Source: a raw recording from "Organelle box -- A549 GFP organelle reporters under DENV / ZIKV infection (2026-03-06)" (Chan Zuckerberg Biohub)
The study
Live A549 human lung adenocarcinoma cells, each well carrying one GFP-tagged organelle marker, were imaged in 3D every 6 h on a spinning-disk confocal, as uninfected, Dengue-virus-infected or Zika-virus-infected wells.

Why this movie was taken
It is one of 17 uninfected control fields (wells A3 and B3; this one is B3) for comparison with 9 Dengue and 9 Zika fields with the same marker. It was not chosen for any event. Left: GFP-tagged VPS35, a marker for retromer / endosomes, as the archive's maximum projection, which may not span the whole cell depth; it is reduced in size, shown at gamma 0.7 with fixed contrast, and the brightest parts can saturate. Right: label-free phase reconstructed from brightfield, one plane. Machine-predicted nucleus and membrane channels are not shown. Scale 0.353 µm per pixel. Only four frames, at 0, 6, 12 and 18 h after the first; filming began a few hours after virus was added to the infected wells. Cells can move, divide or detach unseen between frames. Bleaching, drift and focus are uncorrected. Fields of one well may overlap and are not independent replicates.

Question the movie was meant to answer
In uninfected cells, what do the VPS35 signal and the cells look like over 18 h, and does either change?

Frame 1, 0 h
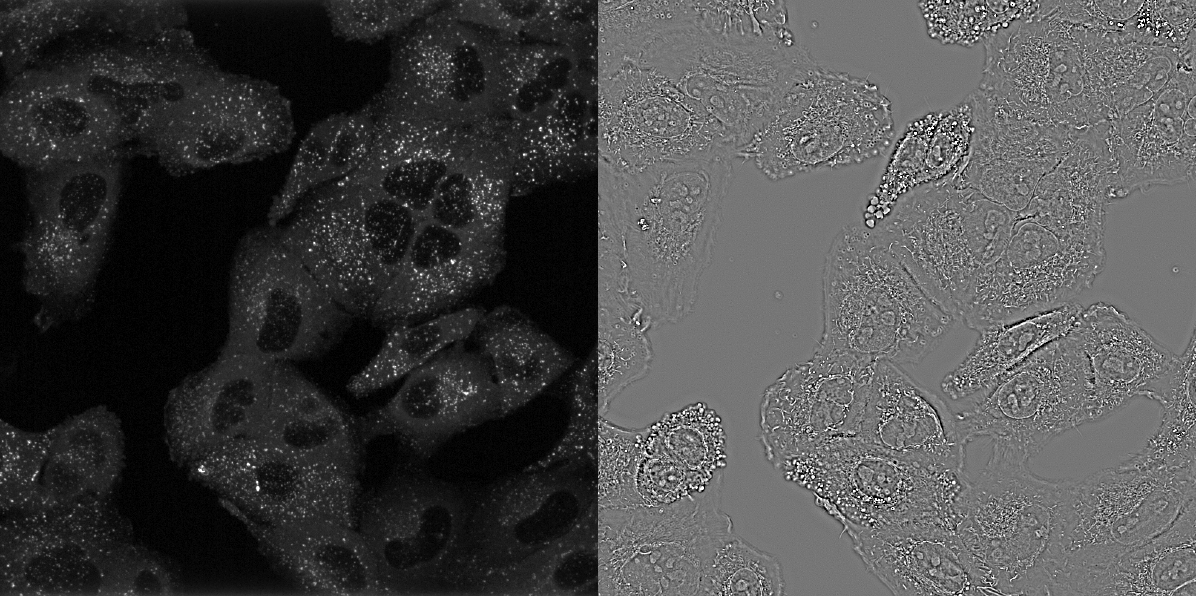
VPS35 is the core scaffold of retromer, a complex that binds the cytosolic face of endosomes and sorts receptors and transporters away from lysosomal breakdown, back to the trans-Golgi network or plasma membrane. From other work, Rab7 and SNX3 help recruit it, so it cycles between a cytosolic pool and endosomal membrane. Flaviviruses such as Dengue and Zika enter through endosomes and remodel internal membranes. These uninfected A549 cells show how far the marker varies without virus.

Both VPS35 pools are visible now: small, separate puncta, presumably retromer-coated endosomes, sit over a diffuse cytosolic haze that is largely excluded from nuclei. Puncta seen across nuclei probably lie above or below them, merged by the projection. Several cells gather endosomes beside the nucleus, as expected if microtubule motors carry them toward the centrosome, while others scatter them to the periphery. Puncta number and brightness differ between neighbours, perhaps through expression, cell thickness or endosomal activity.

The cells form spread, adherent islands with open space to move into, and phase shows intact nuclei with nucleoli. A few compact, strongly granular cells may be thicker or stressed; one frame cannot decide. No clear mitotic figure is visible.

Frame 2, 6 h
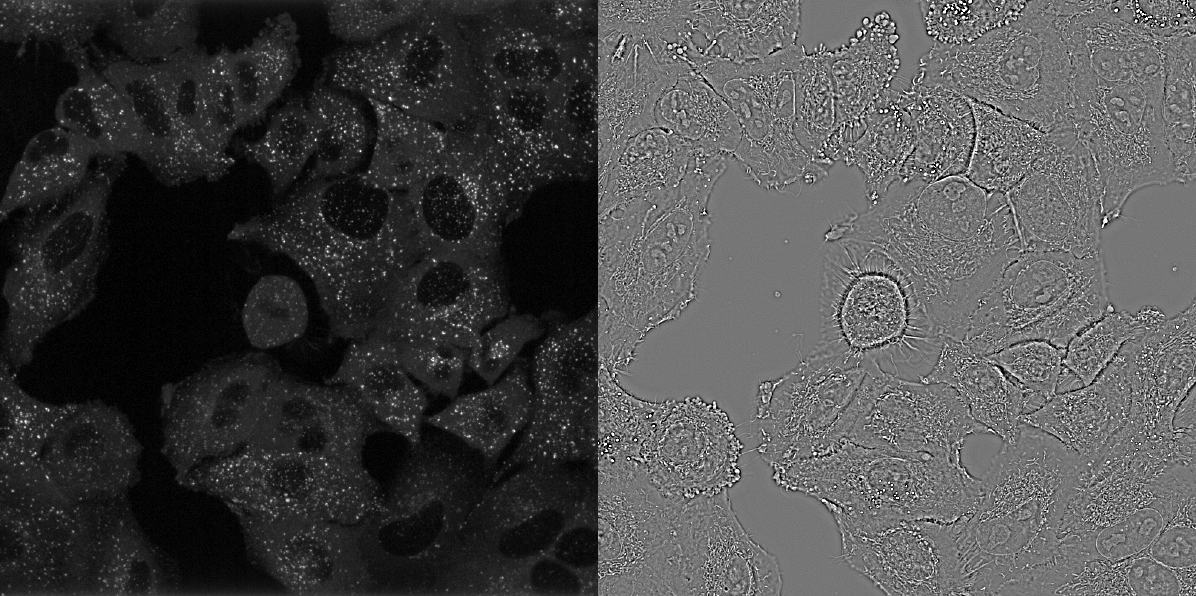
At least one cell has entered mitosis. Beside the central island, where a spread cell lay at 0 h, a rounded cell now hangs on by radiating retraction fibres, which preserve its footholds for respreading. Its VPS35 haze fills nearly the whole body instead of sparing a large nucleus, as expected once the nuclear envelope breaks down. A small dark central patch is probably condensed chromosomes excluding the protein. Its puncta are fainter, and only about a quarter as many are detected as in the spread cell before. VPS35 may leave endosomes in mitosis, or rounding may lift endosomes out of the projected depth. In other cells, Rab5 endosomes gather at the spindle poles before the envelope breaks down, then spread through the spindle region (PMC6163544); no polar cluster is seen here.

The interphase cells keep both VPS35 pools, with puncta still varying between neighbours, so retromer shows no field-wide shift. The cells themselves are motile: the clustered central nuclei have moved apart, the upper-left island now meets the central one, and cell-free ground has shrunk from about 21% to 13% of the field. Small paired cells nearby may be recent daughters, but six-hour gaps hide their origin. The compact granular cell at lower left has spread wider, which argues against its dying.

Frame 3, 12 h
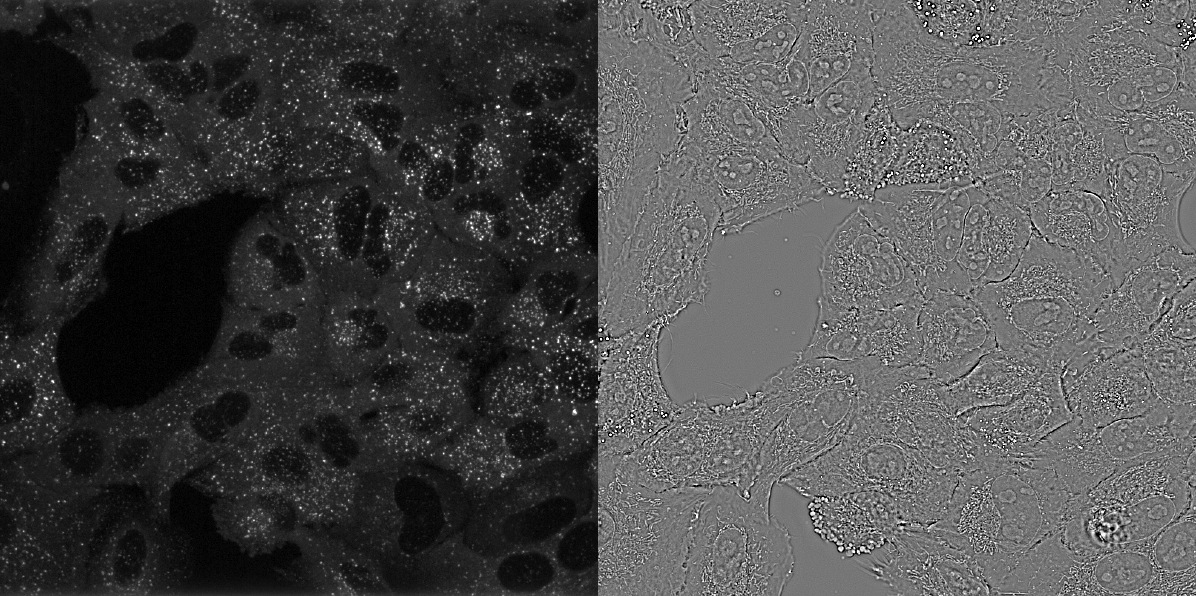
The islands have merged into a nearly continuous sheet: cells now fill almost all the open space on the right, and cells bridging the central gap have cut it in two, a smaller smooth-edged gap and another near the bottom with a compact, blebbed cell at its edge. Only about 6% of the field is now cell-free, half the value at 6 h. Spreading and migration probably did much of this. Division or arrivals from outside may also have added cells, since the nuclei that can be told apart rise from about 30 to just over 40. Several lie in close pairs, but nuclei have not become clearly smaller.

The rounded mitotic cell is gone. Spread cells with small or lobed nuclei occupy its neighbourhood, consistent with completed division, though the gap in time prevents lineage tracing. Several nuclei are indented around dense VPS35 puncta, probably endosomes gathered at the centrosome. Recent mitosis is not needed to explain this, because a weakly labelled interphase cell at lower right has kept a curved nucleus beside its endosomes since 0 h. Its hollow also holds granular, thread-like organelles in phase, so the crowding there is not confined to endosomes.

VPS35 remains as puncta plus haze, with no consistent field-wide change. At upper left, phase shows spread cell material where VPS35 is almost absent, as it already did at 6 h, so some cells probably express little or no tagged protein. A vacuolated body at lower right lies across an intact nucleus with no VPS35 signal of its own; it may be the remains of a dead cell resting on a living one.

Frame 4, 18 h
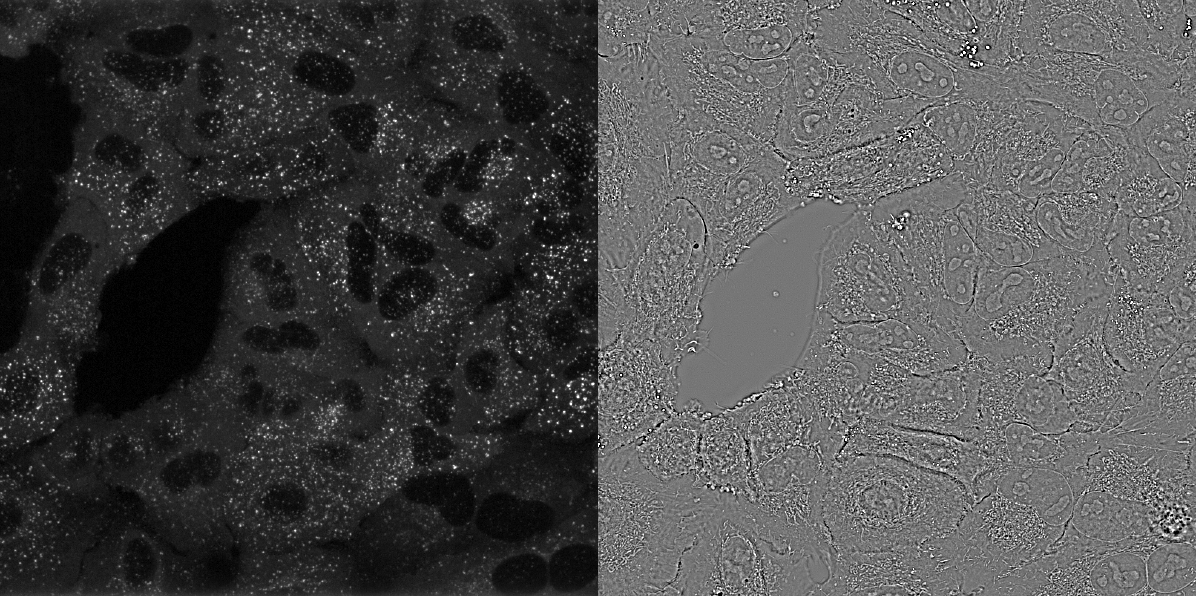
The sheet is still closing. Cells have covered the small gap near the bottom, where the compact blebbed cell has given way to flat ones. The central gap has lost about a fifth of its area, mainly because its left margin advanced by up to 15 µm while the smooth opposite edge stayed within about 2.5 µm along most of its length. Protrusion and migration probably drive this. No clear mitotic figure is visible, though divisions could have passed unseen.

VPS35 keeps its mix of endosomal puncta and cytosolic haze, with no consistent field-wide change. One C-shaped nucleus at right still cups a dense endosome cluster, probably at the centrosome. If this is the same cell, its nucleus now wraps the cluster from the other side while the cluster itself has shifted only about 5 µm, as expected if nucleus and organelle cluster keep pressing on each other while the nucleus turns. At the right edge, one cell holds unusually bright puncta, with about 2.4 times the typical signal per punctum. They may be enlarged or clustered endosomes, or reflect higher expression, showing that such variation arises without virus.

The compact granular cells near the gap's upper edge now form a flatter, elongated strip, arguing against death there. The VPS35-poor region at upper left persists over visible cell material, supporting low expression. The vacuolated body at lower right now lies about 22 µm away, beside an intact nucleus, so it is probably debris carried on the sheet.

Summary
Retromer cycles between cytosol and endosomes, where VPS35 helps rescue receptors and transporters from lysosomal breakdown. In these uninfected A549 cells, VPS35 kept both pools throughout: a nucleus-sparing cytosolic haze and many puncta, presumably retromer-coated endosomes, scattered or gathered beside nuclei. The population around them changed more. At 0 h, spread cells formed islands separated by open space. By 6 h, the islands were making contact and one cell had rounded into mitosis, held by retraction fibres; its VPS35 haze filled nearly the whole cell body and its puncta were fewer and fainter. By 12 h, that rounded cell was gone and spread cells occupied its neighbourhood, consistent with division. The islands had joined into a nearly continuous sheet with more, closely packed nuclei, leaving a central and a lower gap. By 18 h, cells had covered the lower gap and narrowed the central one. Migration and spreading probably drove closure, with division and perhaps arrivals from outside the field adding cells.

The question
Partly answered. All four frames show VPS35 as puncta plus haze, with marked differences between neighbours but no consistent field-wide shift: detected puncta stay between about 77 and 88 per 1,000 µm² of labelled cell area, a spread also seen in three other control fields (76 to 91), and the haze is steady. The cells clearly change: cell-free ground falls from about 21% to 13, 6 and 4% of the field, and one mitosis is visible at 6 h. More area therefore carries signal as cells fill it, which does not mean more VPS35 per cell. Subtle changes within single cells remain unresolved, because projection, focus and bleaching could mask or mimic them. Six-hour gaps hide endosome movement and cell lineages. A few control fields, some perhaps overlapping, cannot represent all controls or establish a viral effect.

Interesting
1. Some indented or C-shaped nuclei lie around VPS35 puncta, in a weakly labelled cell from 0 h and around dense clusters in several cells at 12 and 18 h. Endosomes gathered at the centrosome may occupy the hollow, or crowding may deform the nucleus; other granular organelles share at least one hollow. The association is clear in a few cells, the cause uncertain. Centrosome and microtubule labelling, with brief nocodazole or dynein inhibition, would test it.

2. The central gap's left margin advanced by up to 15 µm between 12 and 18 h while its smooth right edge barely moved. Cells there may differ in protrusion, or tension along an actin cable may hold the edge. I am fairly confident of the asymmetry, not its mechanism. Minute-scale imaging with an actin reporter, then laser cutting of any cable, would help.

3. One cell at the right edge carries unusually bright puncta at 18 h, with about 2.4 times the typical signal each. These may be swollen endosomes, clusters or an overexpression effect; confidence is low from one cell whose puncta are close to the resolution limit. Unprojected stacks, endogenous VPS35 staining and Rab5, Rab7 and LAMP1 markers would distinguish these.

